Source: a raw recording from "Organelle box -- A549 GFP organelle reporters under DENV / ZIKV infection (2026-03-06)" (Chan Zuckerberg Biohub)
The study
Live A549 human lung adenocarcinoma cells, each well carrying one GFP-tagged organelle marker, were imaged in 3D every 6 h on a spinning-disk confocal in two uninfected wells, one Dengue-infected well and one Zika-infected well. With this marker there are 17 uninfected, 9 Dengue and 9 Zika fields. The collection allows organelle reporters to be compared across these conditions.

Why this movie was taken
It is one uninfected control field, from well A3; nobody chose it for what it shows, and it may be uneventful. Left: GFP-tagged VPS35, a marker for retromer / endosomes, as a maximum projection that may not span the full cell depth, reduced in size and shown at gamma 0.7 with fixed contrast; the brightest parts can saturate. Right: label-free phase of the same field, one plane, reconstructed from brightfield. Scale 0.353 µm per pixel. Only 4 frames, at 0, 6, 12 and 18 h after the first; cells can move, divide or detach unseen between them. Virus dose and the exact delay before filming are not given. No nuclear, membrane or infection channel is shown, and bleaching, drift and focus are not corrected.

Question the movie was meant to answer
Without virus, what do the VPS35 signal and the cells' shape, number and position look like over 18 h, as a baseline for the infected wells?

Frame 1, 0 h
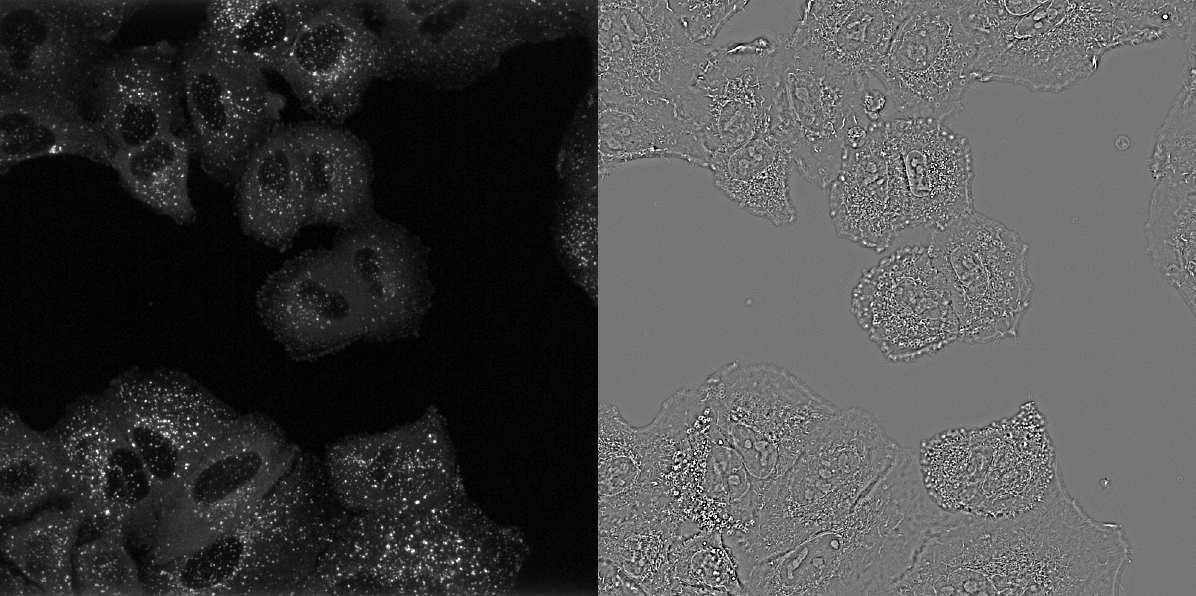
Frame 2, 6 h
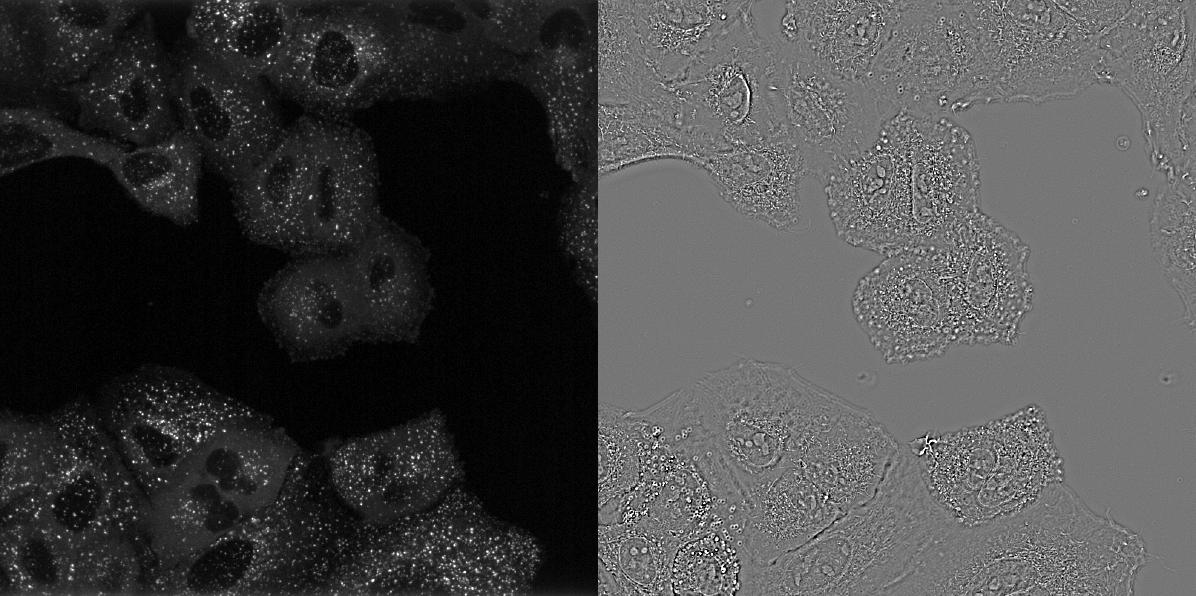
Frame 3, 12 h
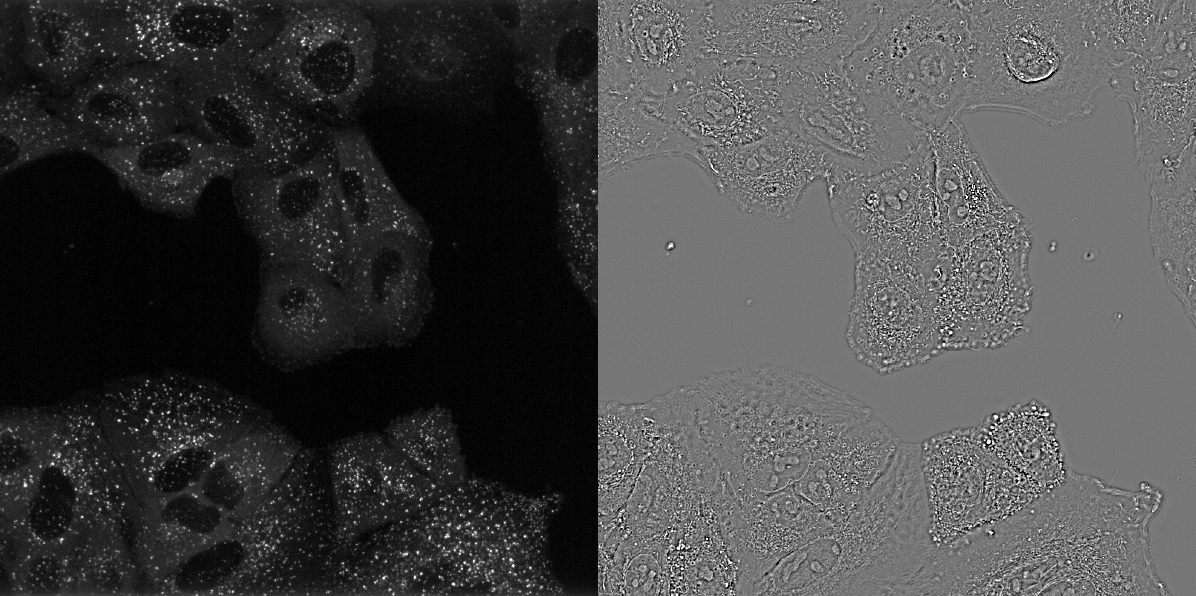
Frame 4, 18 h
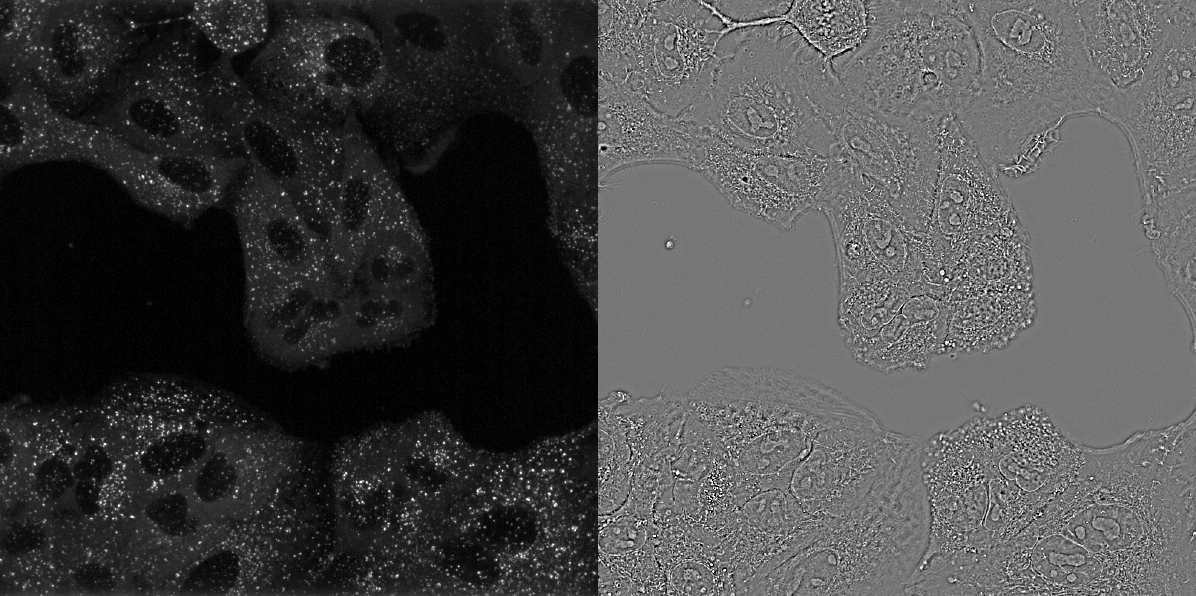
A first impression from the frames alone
VPS35 haze and puncta vary in opposite directions between touching cells. The puncta-poor cell of the lower-left island has a comparatively bright, smooth VPS35 haze, while the neighbour against it has a dimmer haze and many bright puncta; this is clearest at 0 and 6 h. A simple difference in reporter expression should raise or lower both pools together. The pattern therefore suggests that cells differ in the fraction of retromer held on endosomes. Retromer recruitment depends largely on Rab7 and SNX3, so a stable difference in their activity could set it. Excess tagged VPS35 not assembled with VPS26 and VPS29, or greater cell thickness, could also raise the haze. This matters for the infected wells because a diffuse-looking cell can occur without virus.

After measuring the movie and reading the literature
One cell stays hazy with few VPS35 spots
In one uninfected field, one lung cell (and the two cells it appears to become) shows the endosome-coat protein VPS35 as a bright haze with weak spots at all four time points, while the cell touching it shows the reverse; in most cells measured, haze and spots rise together.

No test here reaches the cause: total GFP in 3D, cell volume, a second endosome marker and Rab7/SNX3 staining are all missing.

VPS35 cycles between cytosol and endosomes, so its GFP reporter appears as haze plus spots. The first reader saw one cell with bright haze and few spots against a neighbour with the reverse, and proposed that the pools vary in opposite directions.

The cell is real. It had the highest haze and lowest spot signal in 20 of 20 comparisons with five other regions over four times, though these are repeated measures in one field. At 0 h its punctate fraction was 0.14 against 0.37 in the touching upper neighbour; at 18 h, 0.18 against 0.42. Display settings, saturation and masking do not explain this pair. One nucleus at 0 h became two nuclear areas at 6 h, which I read as a division in the unseen interval; both areas stayed at 0.15-0.20.

The rule is wrong. Haze and spots rose together in 23 of 24 frames of six movies, 18 at p<0.05. Among clearly different adjacent pairs, 20 of 88 uninfected and 14 of 70 infected were opposite; in the main movie 2 of 21, both the named pair.

Persistence is only partly supported. Over 6 h, nuclei keep their fraction rank (0.75, n=51 uninfected) better than neighbours resemble each other (0.25). At 12 h this falls to 0.46 (n=17) against 0.34, and five matches at 18 h give -0.57; infected fields hold at 0.85 (n=18) and 0.93 (n=12). Matching favours nearly stationary nuclei.

Several causes remain. Spots are dimmer than the upper neighbour's, and fewer mainly at 0-6 h, so smaller endosomes are possible. Total signal is below the upper neighbour early but above it later, and always above the lower neighbour, so excess reporter is not excluded. At 18 h a nuclear level of 26 against haze of 87 argues against cleaved GFP (inference). Five mitotic-looking cells had low fractions, 0.05-0.155; a sixth rounded cell was 0.296, below its surroundings but above its field. Another apparently dividing cell gave 0.37 and 0.32.

Maximum projection could contribute: haze follows thickness, spots outside the stack vanish, and size reduction blurs small spots. It should not cut spot signal threefold alone, but without z data this is inference.

The nearest opened paper explains Rab7/SNX3 recruitment; variability of endocytic compartments is known in yeast. What remains is one described case and a baseline: uninfected nuclear rings span fractions of about 0.08-0.37, so diffuse VPS35 alone is not evidence of infection.

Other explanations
1. Fewer or smaller endosomes with normal recruitment. For: H spots are dimmer than the upper neighbour's, and fewer at 0-6 h. Against: spot density nearly evens out by 12-18 h. No second marker. About 0.35; overlaps with the main explanation.

2. Excess or unassembled tagged VPS35. For: highest haze of the six ROIs at all times; total above the lower neighbour at all times and above the upper one at 12-18 h. Against: total below the upper neighbour at 0-6 h, and excess alone need not lower spot signal (inference). About 0.2.

3. Thickness, focus or projection depth. For: no z data; haze in a maximum projection follows thickness, and spots outside the stack would be lost. Against: thickness alone should not cut spot signal threefold (inference). About 0.2 for the pair; likely a large part of the general positive correlation.

4. Cell cycle. For: H appears to divide between 0 and 6 h; five rounded, mitotic-looking cells had fractions 0.05-0.155 v 0.18-0.28 locally. A sixth rounded cell of unclear stage was 0.296 v 0.367 locally but above its field value of 0.264. Against: H's putative daughters are still 0.16-0.20 at 12-18 h, while another apparently dividing cell gave 0.37/0.32. About 0.15 as sole cause.

5. Gamma, threshold, black point, saturation or haze masking. Rejected for H v upper neighbour. About 0.03.

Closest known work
NEAREST OPENED: PMC8247582 (passages read), a review stating that the mammalian VPS35-VPS29-VPS26 trimer needs Rab7 and SNX3 for endosome recruitment. Same: a mechanism that could set the haze/spot split. Different: no unperturbed cell-to-cell difference in the passages read.

PMC7025093 (passages read): yeast single-cell imaging of endocytic compartments finds widespread cell-to-cell variability, with organelle inheritance, age and stress contributing. Same general kind; different organism, markers and mostly mutants.

PMC6031384 (passages read): TBC1D5 inhibition activates Rab7a and can enhance retromer function. Perturbation; no single-cell time course in the passages read.

PMC7420817 (passages read): VPS35-GFP-FRB is functional and on EEA1-positive spots in HeLa; no cell-to-cell partition in the passages read.

PMC5105194 (term search): only a passage on TBC1d5 mutants matched.

PMC8946653 (abstract only): VPS34 inhibition releases PI3P-binding modules from endosomes.

Not openable: Rojas 2008 and Seaman 2009. A search for single-cell localisation variability in human cells was refused because searches had run out.

LEFT AS NEW: only the description of one VPS35-hazy A549 cell over 18 h; variability of this kind is known.

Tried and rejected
- General inverse relation of haze and spots: rejected in main and the other movies.
- Display and threshold causes, and haze masking spots: rejected for H v upper neighbour.
- Division alone: weakened, not excluded.
- Clear infected/uninfected difference: none in two infected fields (median fraction 0.201 v 0.212); infection per cell is unknown.
- Corrected from my first draft: H's total is not always at or below its neighbours'; 'fewer spots' holds mainly at 0-6 h; the nuclear value is for 18 h only; the weak 12 h and sixth rounded-cell results are now reported.

